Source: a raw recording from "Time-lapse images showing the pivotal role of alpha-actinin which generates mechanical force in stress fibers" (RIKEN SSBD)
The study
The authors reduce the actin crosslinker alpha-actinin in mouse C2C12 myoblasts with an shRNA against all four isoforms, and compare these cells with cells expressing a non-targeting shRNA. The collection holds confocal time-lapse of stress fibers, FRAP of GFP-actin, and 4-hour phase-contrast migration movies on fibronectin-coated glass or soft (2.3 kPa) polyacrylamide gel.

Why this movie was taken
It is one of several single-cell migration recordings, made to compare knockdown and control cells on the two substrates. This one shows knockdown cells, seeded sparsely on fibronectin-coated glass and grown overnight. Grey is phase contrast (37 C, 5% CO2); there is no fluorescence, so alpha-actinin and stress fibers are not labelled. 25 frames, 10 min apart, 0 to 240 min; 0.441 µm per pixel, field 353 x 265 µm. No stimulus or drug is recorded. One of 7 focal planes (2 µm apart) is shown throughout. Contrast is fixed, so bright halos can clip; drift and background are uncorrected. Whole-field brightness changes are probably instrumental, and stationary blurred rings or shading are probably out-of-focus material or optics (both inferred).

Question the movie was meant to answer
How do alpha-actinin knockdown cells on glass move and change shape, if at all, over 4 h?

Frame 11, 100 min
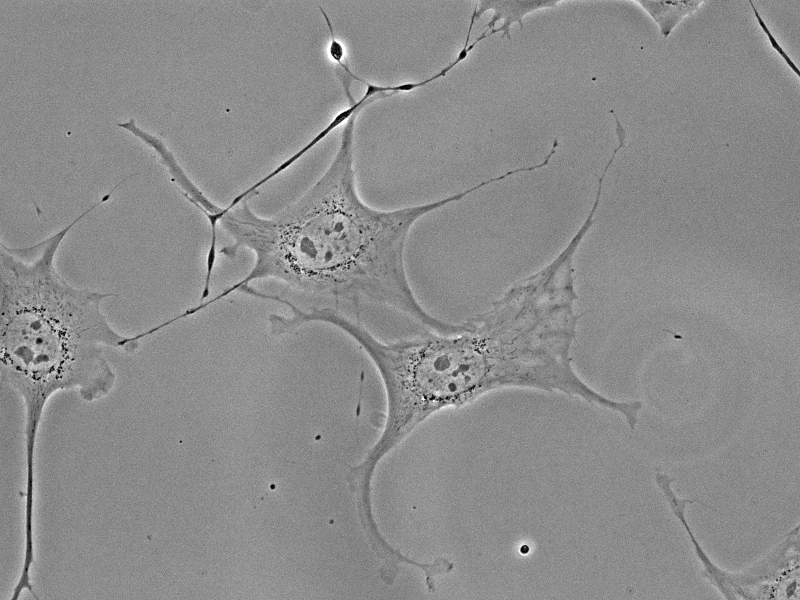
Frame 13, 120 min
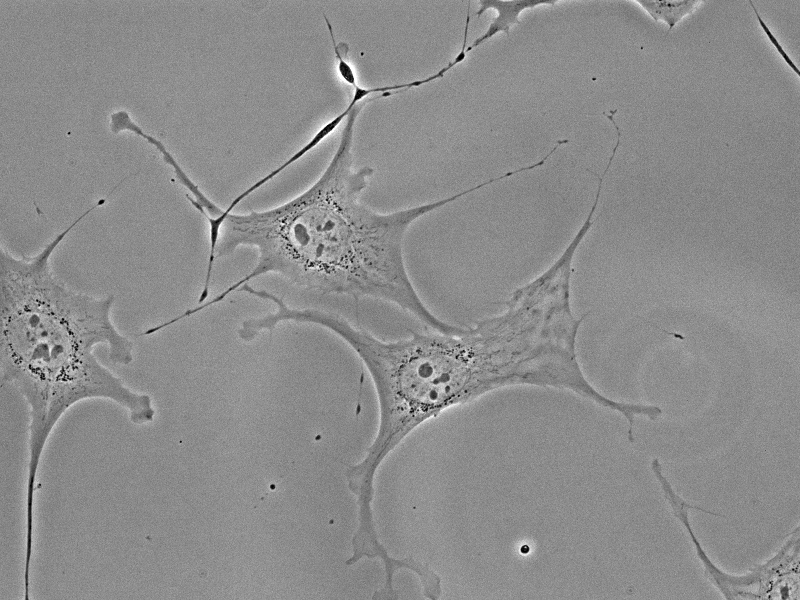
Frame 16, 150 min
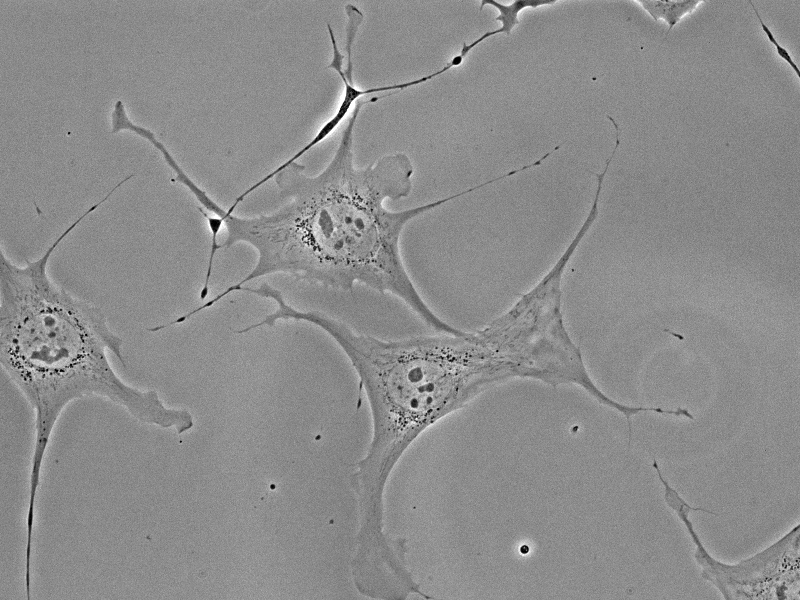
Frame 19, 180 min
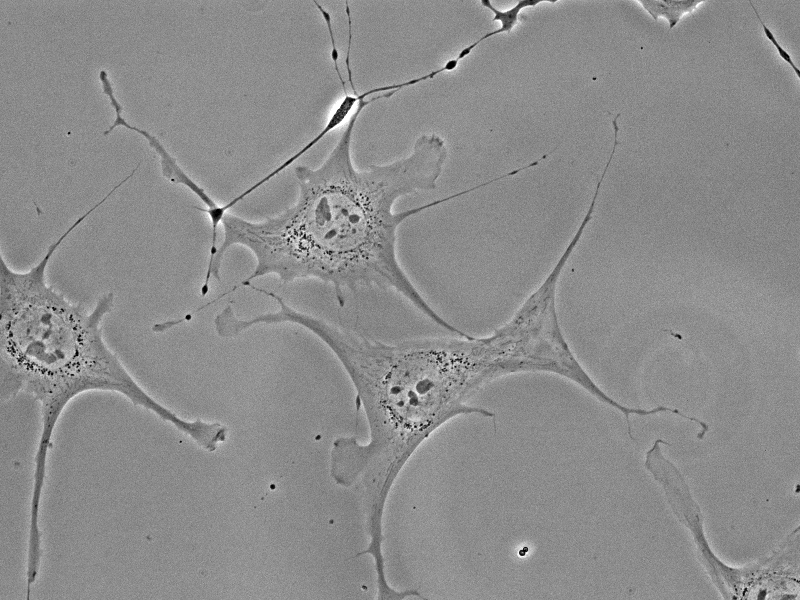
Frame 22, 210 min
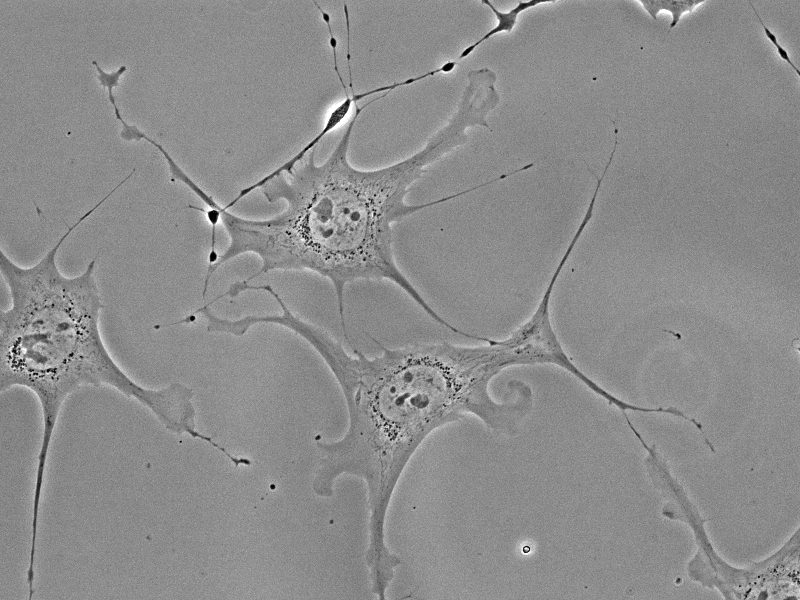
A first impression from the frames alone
Two swellings converge on a branch point, and the merged body passes through it. A halo-ringed swelling creeps along the upper branch, hardly moving during the first hour, then advances faster and joins the junction by about 130 min. Meanwhile a second thickening on the opposite branch lies close to the junction. From 150-160 min a single spindle with granular texture sits beside the junction, and by 220-240 min it has moved several micrometres away along the lower branch, leaving the junction as a small node. The notes describe one swelling spreading on. Convergence and passage through a branch point suggest cargo-like transport or a compact cell body relocating (inference). No nucleus is resolved, so it could also be a cytoplasmic fragment or a shrinking, dying cell.

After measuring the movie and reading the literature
Cytoplasm beads merge at a process branch point
On one thin branched cell process with no visible nucleus, a bead of material slid to a three-way junction, joined a second swelling, and the combined blob then moved several micrometres away down another branch.

The event is real, but it is one event, in one branched process, in one movie; passage away from a branch point was found in 0 of 5 others. Tests that would settle its nature (nuclear stain, other focal planes, faster frames, perturbing tension or motors) could not be run.

A thin three-armed process lies above a spread knockdown myoblast. A halo-ringed bead on its upper arm sits 35-38 µm from the junction for 50 min, jumps inward, reverses at 70 and 90 min, and enters the junction by 130 min. A thickening has meanwhile formed on the left arm, roughly 20-23 µm away, without steadily approaching. The bodies lie side by side at 140-150 min and form one textured spindle, 18 x 4 µm, at 160 min. By 220-240 min its near end is 8-10 µm from the junction.

Stage drift is about 1 µm and the plane is constant. One-plane excerpting and clipped halos bias sizes but cannot produce the tracked disappearance of one body into another; a brief swap between 10-minute frames is possible.

If the bodies merged, their volumes should add. At four thresholds, bead, node and thickening total 159-200 µm3 before and the spindle 144-187 after, within about 10%. In 0203_9 two beads of about 12 µm3 each become one of about 21. Against this, integrated phase darkness falls by about 37% at the main merger and about 14% at the other, and spindle volume drops a further quarter by 240 min. Phase signal is non-linear in thick bodies, so darkness is a poor mass measure, but it does not support conservation, and shrinkage is open.

No nucleus is visible in the spindle, while one is in a thin control cell, and the body was assembled in view. A lamella grows beside the bead during the merger, so the structure is active. In 0203_11 a dividing cell leaves nucleus-free pieces, a possible origin. I favour cytoplasm coarsening along a thinned, beaded process, at about 65%. Cause is untested: tension, contraction and motor transport all remain, and a nucleus outside the field is possible. Beads also occur in 1 of 2 controls, so no link to alpha-actinin is claimed.

The record does not mention it; the primary paper was not available. The nearest result opened is PMC9950420, where puncta travel along retraction fibers and coalesce. What is left is a larger, single example at a branch point: a new case of a known kind.

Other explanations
1. Active motor- or actin-driven packet, or growth-cone-like wave. For: lamella beside the bead, 1 event; net travel to the node. Against: reversals and pauses, which do not exclude bidirectional motors. About 20%.

2. Dying or shrinking fragment. For: beading, high contrast, about a quarter volume loss after frame 17. Against: lamella and new branch during the merger, no disintegration by 240 min. About 10%; could co-occur with the best explanation.

3. Small nucleated cell body relocating. For: textured spindle; the network leaves the field. Against: assembled in view from smaller parts, no nucleus seen. About 3-5%.

4. Overlap of separate cells, or focus. For: only one of seven planes, and a pale process of the cell below touches the junction. Against: same plane throughout, frame-by-frame tracking, summed volume kept at four thresholds. About 3%.

5. Alpha-actinin-specific effect. Not supported: beads also occur in 1 of 2 controls; rates were not compared.

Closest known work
Nearest: PMC9950420 (opened at matching passages). Small puncta move along retraction fibers and coalesce into swellings that become migrasomes; swellings on drawn membrane tubes also move. Same: mobile swellings on thin fibers coalesce. Differs: smaller, fluorescence-marked membrane swellings; no three-way junction or lamella in the passages read. Left as new: one larger example in which the merged body moves off past a branch point.

PMC6627088 (opened at matching passages): review of gondola-like blebs that travel along lipid nanotubes and fuse with the vesicle; gondolas also on urothelial nanotubes. Same: travelling dilation that fuses. Differs: vesicle or nanotube setting, no branch passage in the passages read.

PMC7018976 (opened at matching passages): theory of beads on nanotubes, pearling and energy barriers to two beads fusing. Same: bead fusion. Differs: model only.

PMC10723291 (opened at matching passages): loss of the Rac pathway makes a C. elegans leader cell shed an active enucleate patch. Same: active nucleus-free fragment. Differs: organism, no bead merger in the passages read.

PMC11706780 (not opened; search excerpt): axon pearling from membrane mechanics, about 200 nm scale.

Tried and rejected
Withdrawn after recheck:
- 'The second swelling drifts away before merging'. It came from path traces with different zero points in frames 11-12; a check centroids show no steady trend.
- 'Integrated darkness shows conservation'. The fixed-window sum (58-75 k units) is broad and rises and falls; body-level darkness falls by about 37% at merger and 62% by frame 25.
- 'Earlier merger with the small bead' as a finding: the volume rise is within noise.

Also tried:
- Path kymograph strayed in frames 2, 11 and 12; replaced by centroids.
- First body segmentation was broken by bright granules; holes filled in checks.
- In 0203_9 darkness also drops at merger, about 10,500 to 9,000 to 8,000 (threshold 30, frames 15, 16, 17).
- Right-arm supply: darkness falls from about 28 k to 21-22 k at frames 10-11, but the junction moved at the same time, so not established.
- Steady acceleration: rejected because of reversals.
- Control 0204_6: two beads tracked at frames 17 and 19 stay within about 6 px, no merger; tracking is sparse.

Data handling: one of 7 planes and fixed contrast with clipped halos bias width and darkness, but constant-plane excerpting cannot create a tracked bead that disappears into another. Ten-minute sampling could hide a brief detachment or swap of bodies at frames 13-17.

